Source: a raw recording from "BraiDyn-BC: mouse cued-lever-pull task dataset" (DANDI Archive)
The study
The collection links wide-field calcium imaging of the mouse dorsal cortex to behaviour over 15 sessions of learning to pull a lever for water. The same mice were also imaged at rest and, after training, under anaesthesia during sensory stimulation.

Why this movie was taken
It is one of the sensory sessions, not chosen for its content, so it may be uneventful. Head-fixed, anaesthetised male VG1-GC#124 (VGluT1-Cre::Ai162, 123 days old); GCaMP6s in excitatory neurons, imaged through the intact skull, reports population activity, not single cells. Olfactory bulbs at top, visual cortex at bottom, left hemisphere on the left (possibly rotated or mirrored). Left panel: blue-excited fluorescence, fixed contrast. Right panel: blue minus violet dF/F against each pixel's 25th percentile in this clip, -4.7% (black) to +15.7% (white), so zero is dark grey; some blood-flow signal can remain on vessels. Excerpt of 199 frames, 0 to 59.4 s, about 0.3 s apart, each averaging 9 raw frames. Scale not recorded. Stimuli: white noise 3.8-4.8, 32.4-33.4, 57.4-58.4 s; right whisker pad 12.6-13.6, 41.0-42.0 s; flashing light to left eye 23.5-24.5, 49.2-50.2 s.

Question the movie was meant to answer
Does activity across the dorsal cortex change around each kind of stimulus, and if so where, when and how consistently, compared with activity between stimuli?

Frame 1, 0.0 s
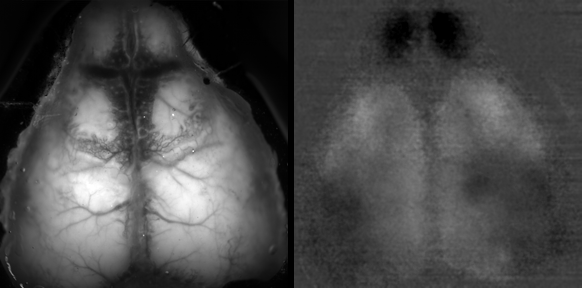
The mouse's dorsal cortex lies exposed under intact skull, with two hemispheres split by the midline sinus and the paired olfactory bulbs in front. VGluT1-expressing excitatory neurons carry GCaMP6s, which brightens as calcium enters during spiking, so each pixel pools many cells and their processes. Blood in surface vessels and bone absorbs light, so raw brightness does not rank areas by activity.

Sound, whisker deflection and light reach cortex through separate thalamic relays. From known anatomy, right-whisker input should reach left barrel cortex, left-eye light mostly right visual cortex, and noise the auditory cortex at the far lateral edges, which this view catches poorly. The experiment asks whether such responses rise above the ongoing activity, which under anaesthesia often comes as slow, widespread waves.

No stimulus of this clip has yet been given, but the cortex is not uniform. Frontal and anterolateral cortex is moderately raised in both hemispheres, roughly symmetrically, while a right parietal-somatosensory patch and left posterolateral cortex sit nearer baseline. This probably captures one phase of ongoing, bilaterally coordinated activity. Both bulbs lie well below their own baseline; reduced activity, residual blood-flow signal or slow drift could each explain that, and one frame cannot separate them.

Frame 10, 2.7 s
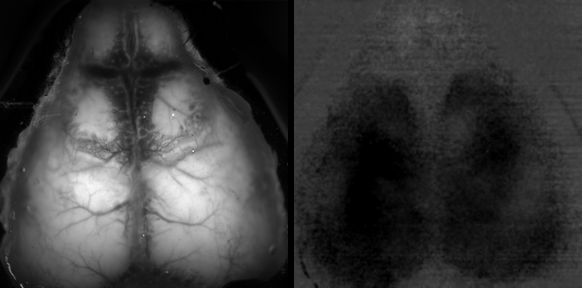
A wave of excitatory activity, already underway when the clip opens, crosses both hemispheres and then collapses, all before the clip's first stimulus. From the frontal, anterolateral and medial cortex raised at the start, activity fills most dorsal cortex by 0.6 s. By 1.2 s it is strongest in paired medial frontal areas beside the midline and in posterolateral cortex, more on the right. At 1.8 s only these late areas and a little visual cortex stay raised, and by 2.7 s nearly all cortex is below baseline, deepest in left lateral somatosensory-parietal cortex.

This spread and shutdown resemble the Up and Down states of anaesthetised cortex, in which recurrent excitation carries the wave until adaptation and inhibition probably end it. The true starting site lies before the clip, so a front-to-back order is only likely. GCaMP6s decays slowly, so spiking probably fell before the signal did.

Both bulbs rise steadily throughout, from about 4% below baseline to just above it, without following the wave's peak or its collapse. They therefore seem to ride a slower process of their own, either bulb activity or residual blood-flow signal. Any sound response at 3.8 s must be judged against cortical swings this large.

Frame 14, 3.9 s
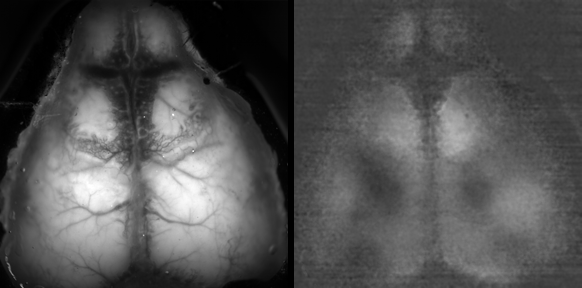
The cortex starts a new spontaneous Up-like wave before the noise begins. The silent phase bottoms out around 3.0 s. By 3.3 s excitatory neurons are recovering in right medial frontal cortex and lateral-posterolateral cortex of both hemispheres, and by 3.6 s posterior cortex has joined. At 3.9 s activity is strongest in paired medial frontal cortex and right posterolateral cortex, while a somatosensory-parietal patch in each hemisphere, larger on the left, still lags.

Unlike the first wave, which spread mainly backwards in view, this one rises from separated sites almost together, suggesting linked networks probably coordinated by long-range cortical, callosal or thalamic connections. The lagging patches may be recovering more slowly from their deep silence.

Noise starts at 3.8 s, so it cannot have triggered the rise, though it could add to the 3.9 s signal. The bulbs keep climbing much as they did through the collapse and the silence, the left now faster, so the cortical cycle does not set their pace.

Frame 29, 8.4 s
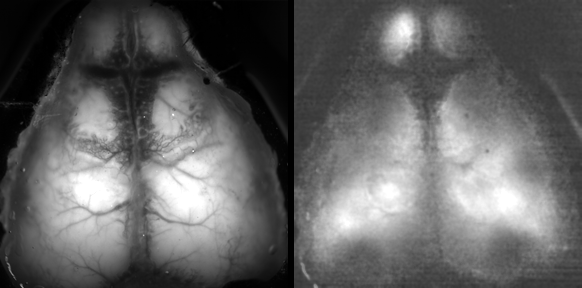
The cortex completes its second Up-like wave, falls silent, then builds a third with a different pattern. Around 4.8 s excitatory activity is strong in paired medial frontal and posterolateral cortex, the sites already rising before the noise. It fades by 5.4 s, and by 6.0 s most cortex is below baseline. Noise may have added to this wave, but no distinct auditory focus separates from it.

The third wave is underway by 6.9 s, about two seconds after the noise ended, so it is probably spontaneous, though a delayed influence cannot be excluded. By 8.4 s it is strongest in a somatosensory-parietal to posterolateral band on both sides, including the left parietal patch that lagged before. That patch can therefore join strongly, and recruitment varies from wave to wave; part of visual cortex stays low in each hemisphere.

The bulbs, especially the left, keep brightening through the cortical silence. This suggests partly independent bulb activity, although residual blood-flow signal remains possible.

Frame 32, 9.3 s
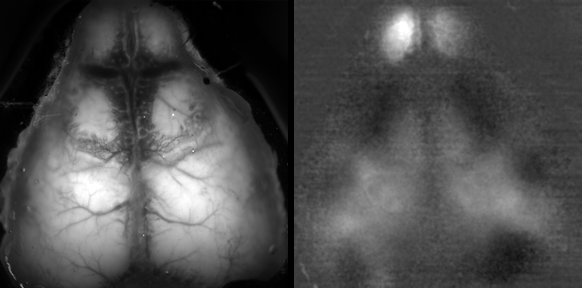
The third wave collapses, with excitatory neurons quieting area by area in both hemispheres. Anterolateral frontal cortex is already fading at 8.7 s, to 2-3%, while medial frontal cortex and the somatosensory-parietal to posterolateral band remain active. The left parietal patch has begun to fade, but the posterolateral foci hold. The whole band then drops from 9.0 s, and by 9.3 s less than half of its peak remains, while anterolateral frontal cortex falls below baseline on both sides.

No stimulus is present, so the network probably ends this Up-like state itself. What remains along the band may be lingering GCaMP6s signal where activity was strongest, rather than continued spiking.

The right visual patch deepens below baseline. Having taken little part in this wave's peak, it was probably not silenced by local exhaustion; lost input or inhibition fits better, though residual blood-flow signal remains possible. Both bulbs, the left more strongly, stay high throughout, further evidence that their signal is not tied to the cortical cycle.

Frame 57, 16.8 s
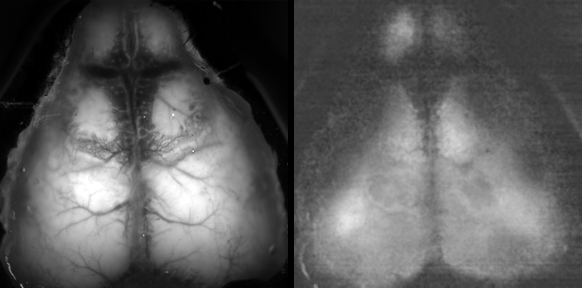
The cortex keeps cycling, and right-whisker stimulation (12.6-13.6 s) begins as a weak fourth wave collapses. At 10.5 s right visual cortex, deepest in silence at 9.3 s, becomes active while most cortex is quiet, supporting the idea that it had not been exhausted. Frontal cortex and a left posterolateral focus are raised by 11.7-12.0 s, but by 12.6 s that focus is back near baseline.

While the whiskers move, the left focus reactivates to almost 5% by 13.2 s, as its right counterpart falls 2% below baseline and medial and parietal cortex stays silent. This is the strongest left bias so far. Anterolateral cortex rises on both sides at the same time, and by 14.4 s a fifth wave fills nearly all cortex, strongest at the left focus. Timing, place and side fit crossed input to barrel cortex that helped recruit the wave, though one trial cannot prove it.

Activity collapses by 15.3 s. By 16.8 s a sixth wave fills medial frontal and posterior cortex, again peaking at the left focus without a stimulus. That site is therefore also favoured spontaneously, but this time its right counterpart rises with it. Both bulbs sink slowly, the left from about 14 to 7% and the right from about 6 to 3%.

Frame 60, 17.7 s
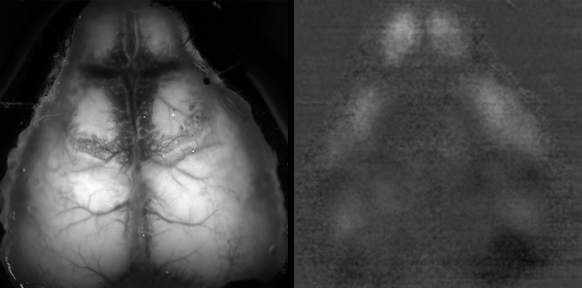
The sixth wave shuts down across most dorsal cortex as excitatory neurons in both anterolateral frontal areas become active. Medial frontal and posterior cortex fade steadily from 16.8 s and are near or below baseline by 17.7 s, with only a weak residue at the left posterolateral focus. Anterolateral cortex, quiet at the wave's peak, rises slightly by 17.1 s, mainly on the right, then forms paired bands that are clear by 17.7 s and stronger on the right.

Lingering GCaMP6s signal cannot explain these bands, because they brighten while their neighbours dim. They could be the wave's late lateral spread or the start of another; the opening wave was also raised frontally and anterolaterally when first seen. Their bilateral pairing suggests callosal or shared thalamic drive, and no stimulus is present.

Right visual cortex, weakest in the wave, again falls deepest, as at 9.3 s, so the pattern repeats. The right bulb brightens towards the left's level during the cortical collapse, so the size of the bulbs' asymmetry varies.

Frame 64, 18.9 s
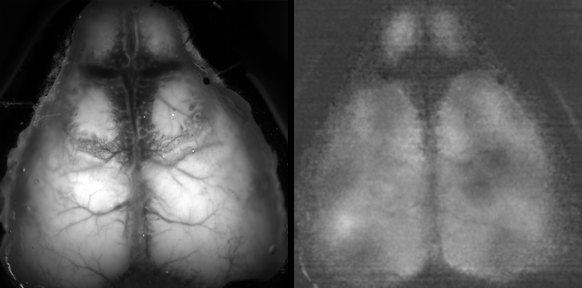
The anterolateral bands prove to be the start of a seventh wave, not the sixth wave's late spread. At 18.0 s they strengthen while the medial and posterior cortex between and behind them reaches its deepest silence. By 18.3 s excitatory neurons are activating medially and backwards, and by 18.6 s nearly all cortex has joined. That slow local build-up followed by rapid recruitment suggests the frontal network tipped recovering neighbours into an Up-like state, probably through recurrent and long-range connections, though shared thalamic drive remains possible.

By 18.9 s the bands are fading while paired medial frontal cortex and the left posterolateral focus peak, an order that resembles the first wave's. No stimulus is present, so this focus has now peaked in two successive spontaneous waves.

A right somatosensory-parietal patch lags, as in earlier waves, while right visual cortex climbs from deep silence to partial activity. Their differing recovery suggests local excitability or input shapes each wave's route.

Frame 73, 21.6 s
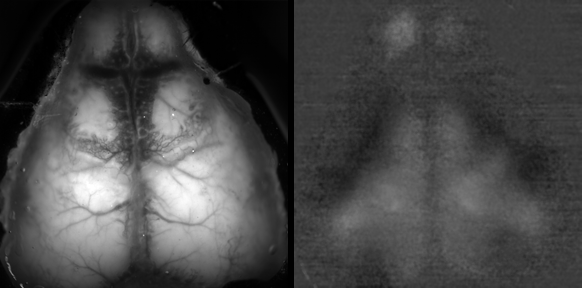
The seventh wave peaks and fades, and an eighth follows after only a brief, incomplete lull. At 19.2 s excitatory neurons are most active in paired medial frontal cortex and the left posterolateral focus, which still hold at 19.8 s while the rest dims. By 20.4 s most cortex is near baseline, but the right somatosensory-parietal patch, weak throughout the seventh wave, is now slightly above its surroundings. By 21.0 s it is among the strongest areas of a new wave spanning medial frontal, parietal and posterolateral cortex on both sides.

Having taken little part before, its neurons were probably less adapted and readier to fire, though altered thalamic drive could also explain this. Anterolateral cortex, which led the seventh wave, contributes little and falls deepest by 21.6 s, leaving a fading parietal-posterolateral band. The eighth wave is also less biased to the left focus.

Both bulbs fade together, the left from about 6 to 3.5% and the right from about 4 to 1%. No stimulus is present, so the coming flash will again meet a changing cortex.

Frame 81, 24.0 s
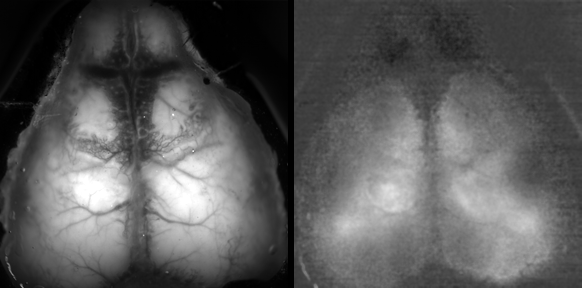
The cortex falls into a deep silence, then starts a ninth wave from the back, before the flash begins at 23.5 s. By 22.5 s frontal and lateral cortex is far below baseline on both sides. At 22.8 s excitatory neurons in visual cortex of both hemispheres are already active while anterolateral cortex stays silent. Activity spreads forward along medial cortex by 23.1 s, and nearly all cortex has joined by 23.7 s. This reverses the seventh wave's frontal start, so no single region paces the cycle; wide-field imaging in isoflurane-anaesthetised rats also found shifting onset sites (PMC7835516).

By 24.0 s, mid-flash, activity peaks in a left parietal patch and both parietal-posterolateral bands, while medial visual cortex has dimmed. Right lateral visual cortex instead strengthens, from about 5 to 8%, as its left counterpart stays flat at 4%. The two sides were nearly equal just before, so this new right bias, about half a second after flash onset, fits crossed left-eye input, although it rides on a wave already rising.

Both bulbs reach or pass just below baseline, ending a slow decline.

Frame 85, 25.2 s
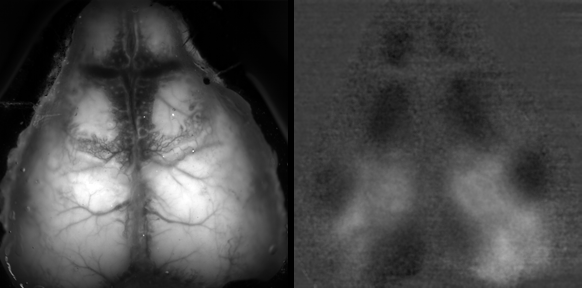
The ninth wave shuts down from the front, but excitatory neurons in right posterolateral visual cortex stay active, now the best candidate for a flash response. Parietal and posterolateral bands peak around 24.3 s. Frontal cortex then fades, and by 25.2 s both anterolateral areas and a lateral patch in each hemisphere, deeper on the right, lie well below baseline.

Right lateral visual cortex strengthens to about 9% by 24.3 s, holds near 7% through 24.9 s and is among the strongest areas at 25.2 s, after the flash ends at 24.5 s. Left visual cortex sinks, deeply near the midline, with only a weak lateral strip. The right-over-left difference grows from about 1% before the flash to 6%. This reverses the collapses at 9.3 and 17.7 s, when the right side fell deepest, and fits crossed left-eye input through the thalamus. Lingering GCaMP6s signal may prolong it.

The case is not proven by one trial: right visual cortex also activated without a stimulus at 10.5 s, though with a smaller bias, and its medial part is dim here. The second flash tests repeatability.

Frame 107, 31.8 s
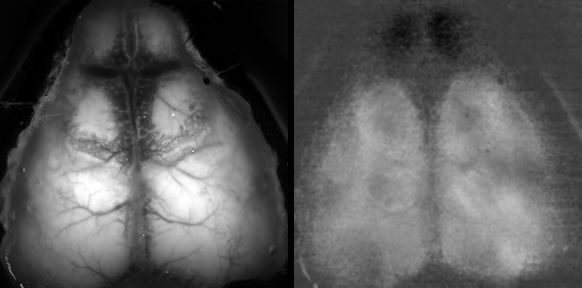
Right lateral visual cortex surges on its own after the flash, then stays the cortex's most persistent active site. From 25.2 s, while the rest of cortex falls silent, its excitatory neurons climb to 9% by 25.5 s and 15% by 26.1 s, the strongest visual signal so far, about 1.6 s after the flash ended. A tenth wave fills medial and posterior cortex only by 26.4 s, so this focus led it and may have seeded it. The delay is late for direct retinal drive; recurrent or thalamocortical rebound in neurons driven by the flash is more likely. The focus outlasts most of the 27.3 s lull.

At 28.5 s visual and anterolateral cortex are active in both hemispheres around deeply silent parietal patches; medial activity follows by 29.7 s. At 30.6 s anterolateral and visual cortex again surround a quiet centre, and by 31.8 s nearly all cortex has joined, before the noise. Separate frontal and posterior starts thus repeat, with right visual cortex consistently favoured, unlike before the flash.

Both bulbs stay low, drifting slightly further below baseline; residual blood-flow signal could contribute.

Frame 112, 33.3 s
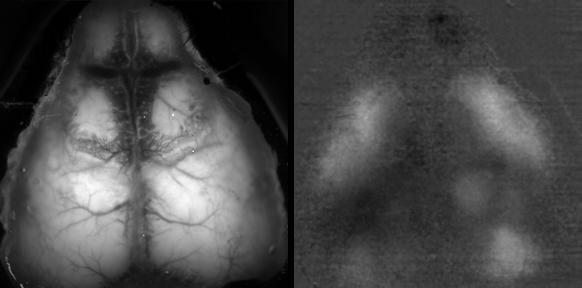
The latest wave shuts down from parietal and medial posterior cortex forward, leaving excitatory neurons active in separate sites as the noise plays. Parietal and posterior cortex drops sharply by 32.4 s, while medial frontal cortex holds slightly longer and fades from 32.7 s. By 33.3 s the midline areas and left parietal cortex lie below or near baseline between paired anterolateral bands.

These bands sharpen at 32.7 s, after noise onset, but they were stronger still at 31.2 s, before it, and similar bands formed without a stimulus at 17.7 s; the first noise coincided with medial frontal and posterolateral activity instead. Sound is therefore not a convincing cause, and no separate auditory focus appears at the lateral edges. They may herald another wave, as before.

Right lateral visual cortex again outlasts its surroundings, with only a weaker left counterpart. A small right parietal patch also holds to 33.0 s while its left counterpart falls to baseline, so local circuits can still differ between hemispheres. Both bulbs stay slightly below baseline.

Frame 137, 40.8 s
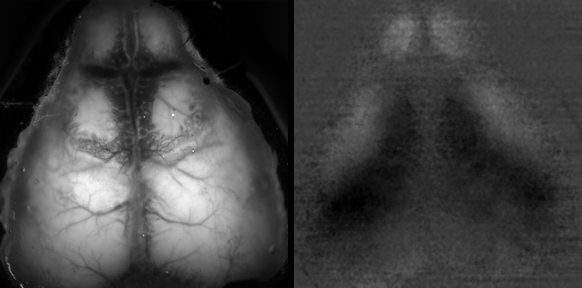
The anterolateral bands become the core of a new wave, recruiting medial and posterior cortex only partly. By 34.5 s excitatory neurons there are strongly active while a left parietal patch stays silent. At 35.7 s the bands remain strong although medial and posterior cortex has shut down, so lateral circuits can probably sustain an Up-like state without the rest. By 37.2 s the pattern has reversed, with medial and posterior cortex active and the bands near baseline.

As that wave fades, paired parietal patches outlast it at 38.4 s, stronger on the right. A weaker wave follows at 39.3 s, which a left somatosensory-parietal patch does not join, perhaps through adaptation. The bands then rise again, to about 6% at 40.2 s, while medial and posterior cortex sinks into deep silence by 40.5 s: a second spell of lateral activity without the rest. Right lateral visual cortex loses its special prominence, so any flash-related bias was temporary.

Both bulbs, low through the strong waves, rise together from about 37.8 s. By 40.8 s posterior cortex begins to recover, but left parietal-posterolateral cortex, including probable barrel cortex, is still deeply silent, giving the whisker stimulus at 41.0 s a clearer test than the first.

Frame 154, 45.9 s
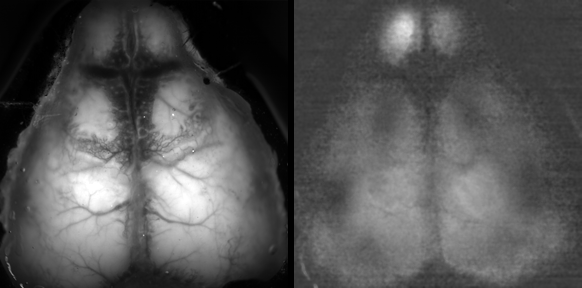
A new wave starts from the back before the right whiskers move, and the left posterolateral focus joins during the stimulus with the same left bias as in the first trial. Posterior cortex begins to recover by 40.8 s and visual cortex is active by 41.1 s, when the left focus is still near baseline and weaker than its right counterpart. By 41.7 s, mid-stimulus, excitatory neurons are active across nearly all cortex, but the left focus now leads the right (6 against 3%), and it outlasts most cortex to 42.3 s. This change of side within about 0.6 s fits crossed input to barrel cortex. Frontal cortex is similarly active, however, and the same focus peaked in unstimulated waves, so whisker input probably biased a wave already underway.

Activity collapses by 42.6 s, sparing a faint right parietal patch. Without a flash, paired visual areas activate by 43.2 s, then frontal cortex by 44.1 s. The anterolateral bands peak near 45.0 s over a quiet posterior cortex, which rejoins by 45.9 s, strongest in parietal cortex, slightly more on the right. This back-to-front sequence suggests long-range recruitment, possibly with thalamic drive.

Both bulbs climb from 41.4 s through active and silent phases alike; the right levels off near 5% while the left continues to 11%.

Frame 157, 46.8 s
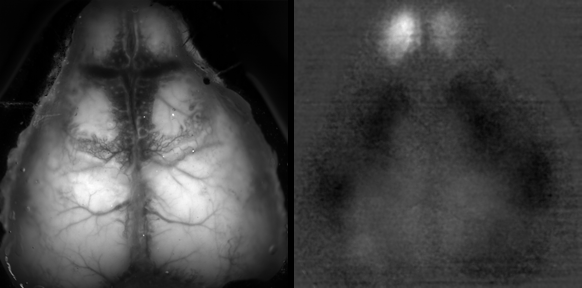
The wave that began in the anterolateral bands ends by shutting down from the sides toward the midline. As those bands fade at 46.2 s, excitatory neurons in paired medial frontal cortex hold or slightly strengthen alongside parietal cortex. This late medial phase resembles the first and seventh waves, so the lateral-to-medial order recurs without a stimulus. By 46.5 s activity drops almost everywhere, and by 46.8 s anterolateral and lateral somatosensory cortex lies far below baseline on both sides, while medial and parietal cortex is only near baseline. The sites recruited first thus fall deepest first, consistent with local adaptation; the remaining signal may be GCaMP6s decay.

A small left visual patch, relatively dim at 46.2 s, stands slightly above its surroundings by 46.8 s, because it holds near 1-2% while they fall. That may be slower decay or weak continuing local activity; it does not itself brighten, and it comes well before the flash at 49.2 s.

The left bulb stays strongly raised through the collapse while the right dims slightly.

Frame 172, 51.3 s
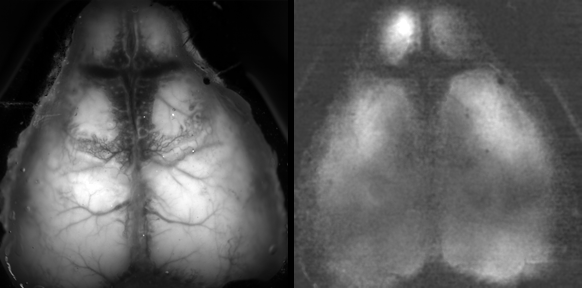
The second flash (49.2-50.2 s) again shifts activity toward right lateral visual cortex, repeating the first flash. A wave comes first: the weak left visual patch now brightens, as excitatory neurons in visual cortex of both hemispheres, more on the left, are active by 47.4 s while anterolateral cortex stays silent. Most cortex joins by 48.3 s, then activity retreats to the anterolateral bands by 49.2 s, leaving right visual cortex among the quietest areas.

By 49.8 s, mid-flash, visual cortex on both sides has activated, most strongly on the right. At 50.4 s a right lateral visual focus persists while the left nearly falls silent, and by 51.3 s the right is again strong within a broader wave. The right side goes from below the left to about 4% above it within a second of flash onset, as in the first trial, which fits crossed left-eye input; callosal or stray-light drive might explain the left activity. Unstimulated waves also start here, but this mouse showed the same right-sided rise after both flashes of another session, so a visual response is likely and chance a poor explanation.

The left bulb remains high throughout.

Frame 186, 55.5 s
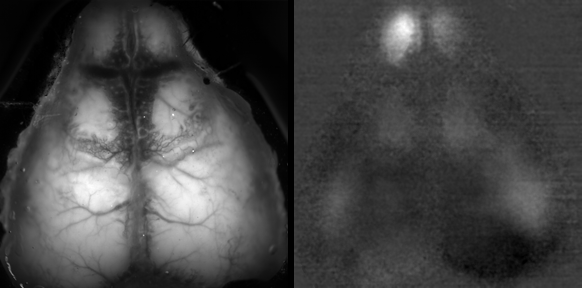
Right lateral visual cortex reaches its strongest activity of this episode at 51.9 s, about 1.7 s after the flash ended, with only a faint left counterpart. The first flash was followed by a similar right-sided surge at a similar delay (26.1 s, about 1.6 s after it ended), so the response seems to have two phases, an early rise during the flash and a larger late surge. Direct retinal drive should be over by now. Recurrent cortical or thalamocortical rebound probably re-engages neurons the flash had driven, here together with a passing wave, whereas after the first flash the focus surged before the wave.

The wave then splits. By 52.8 s excitatory neurons in the anterolateral bands peak, more on the right, while medial and most visual cortex falls silent; the right visual focus shrinks but persists faintly to 53.4 s. By 54.0 s a weaker, diffuse wave fills nearly all cortex without favouring that focus, then retreats by 54.9 s to paired medial frontal and posterolateral areas.

By 55.5 s right visual cortex is the most silent region, perhaps through adaptation, though it also fell deepest before any flash. Its bias thus ends sooner than after the first flash. The left bulb stays high throughout.

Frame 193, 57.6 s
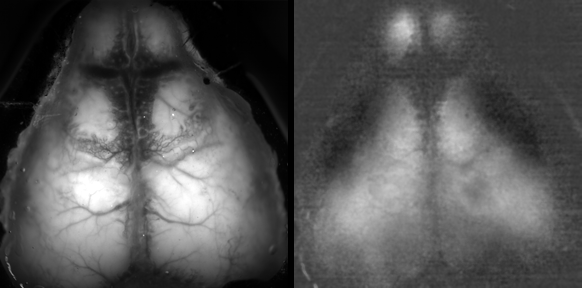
The cortex passes through a brief, near-global silence and starts another wave from the back, before the last noise begins at 57.4 s. The posterolateral foci fade by 56.1 s, leaving only a faint left visual patch. By 56.4 s, excitatory neurons are active in visual cortex, more on the right, and in left parietal cortex. By 57.0 s activity spans posterior and medial frontal cortex. Right visual cortex thus goes from deepest silence to leading the wave within a second, so strong adaptation is a poor explanation for its quiet at 55.5 s; lost input or inhibition fits better. It also leads without a flash but then dims, unlike its persistence after both flashes.

Anterolateral cortex stays at or below baseline throughout, sharply bordering active tissue, so recruitment is selective. A small right parietal patch lags again.

By 57.6 s right visual cortex dims almost to baseline and medial visual cortex weakens, while left lateral visual, medial frontal and posterolateral areas hold or strengthen. The first noise met a similar pattern, but both waves began beforehand, and no auditory focus appears. The left bulb dims slightly.

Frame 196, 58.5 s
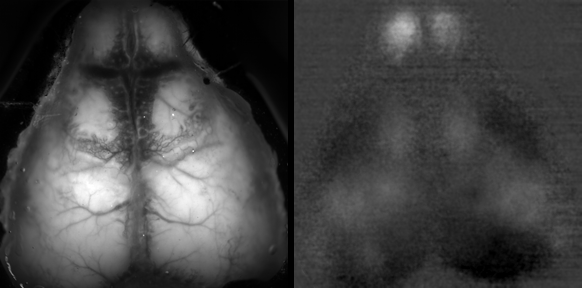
The wave peaks and then shuts down while the last noise is still playing, so sound neither sustains it nor adds an auditory focus. At 57.9 s excitatory neurons are still strongly active in paired medial frontal cortex and the posterolateral foci. These fade together by 58.2 s, and by 58.5 s only weak residues remain, probably partly GCaMP6s decay. The three noises met a rising wave, a collapsing one with anterolateral bands, and now a peaking and failing one, so no consistent sound response emerges.

Right visual cortex, which helped lead this wave, is already below baseline at 57.9 s and becomes the deepest silent area, while a thin left visual strip stays faintly raised. Local adaptation or inhibition could explain its early exit, without the persistence seen after flashes.

The right parietal patch never catches up: at the peak it reaches only about half the level of its left counterpart, so it joined weakly rather than merely late. Anterolateral cortex recovers slightly but does not join. The right bulb stays near 4-5% as cortex quiets; the left sinks slowly but remains well above it.

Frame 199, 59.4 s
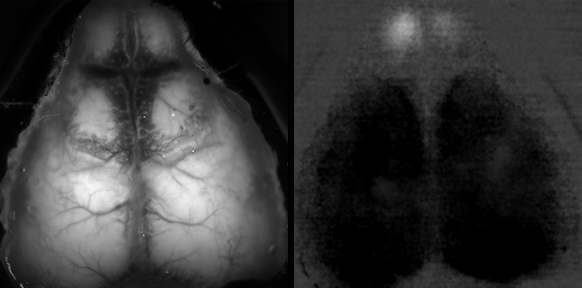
The cortex ends the clip in deep, near-global silence as excitatory neurons in both hemispheres fall quiet together. Medial frontal and posterolateral residues weaken by 58.8 s and are largely gone by 59.1 s. By 59.4 s all cortex is below baseline and much of it has reached the display's lower limit, which right visual cortex reached first, while the midline sinus stays near baseline, so the fall follows cortical tissue. Withdrawal of recurrent excitation, with adaptation and inhibition, probably explains it; slow GCaMP6s decay may explain why the signal keeps sinking.

Small left parietal and right lateral somatosensory patches fall less. Neither brightens, so they are not evidence of a new wave.

The noise ended at 58.4 s, but the second noise was followed by strong anterolateral activity, so this silence is not a consistent sound effect. Across the clip, the flashes have a repeated local response, and the two whisker stimuli a weaker repeated bias toward the left posterolateral focus.

Both bulbs decline slowly, the left still near 7%, without sharing the cortical collapse.

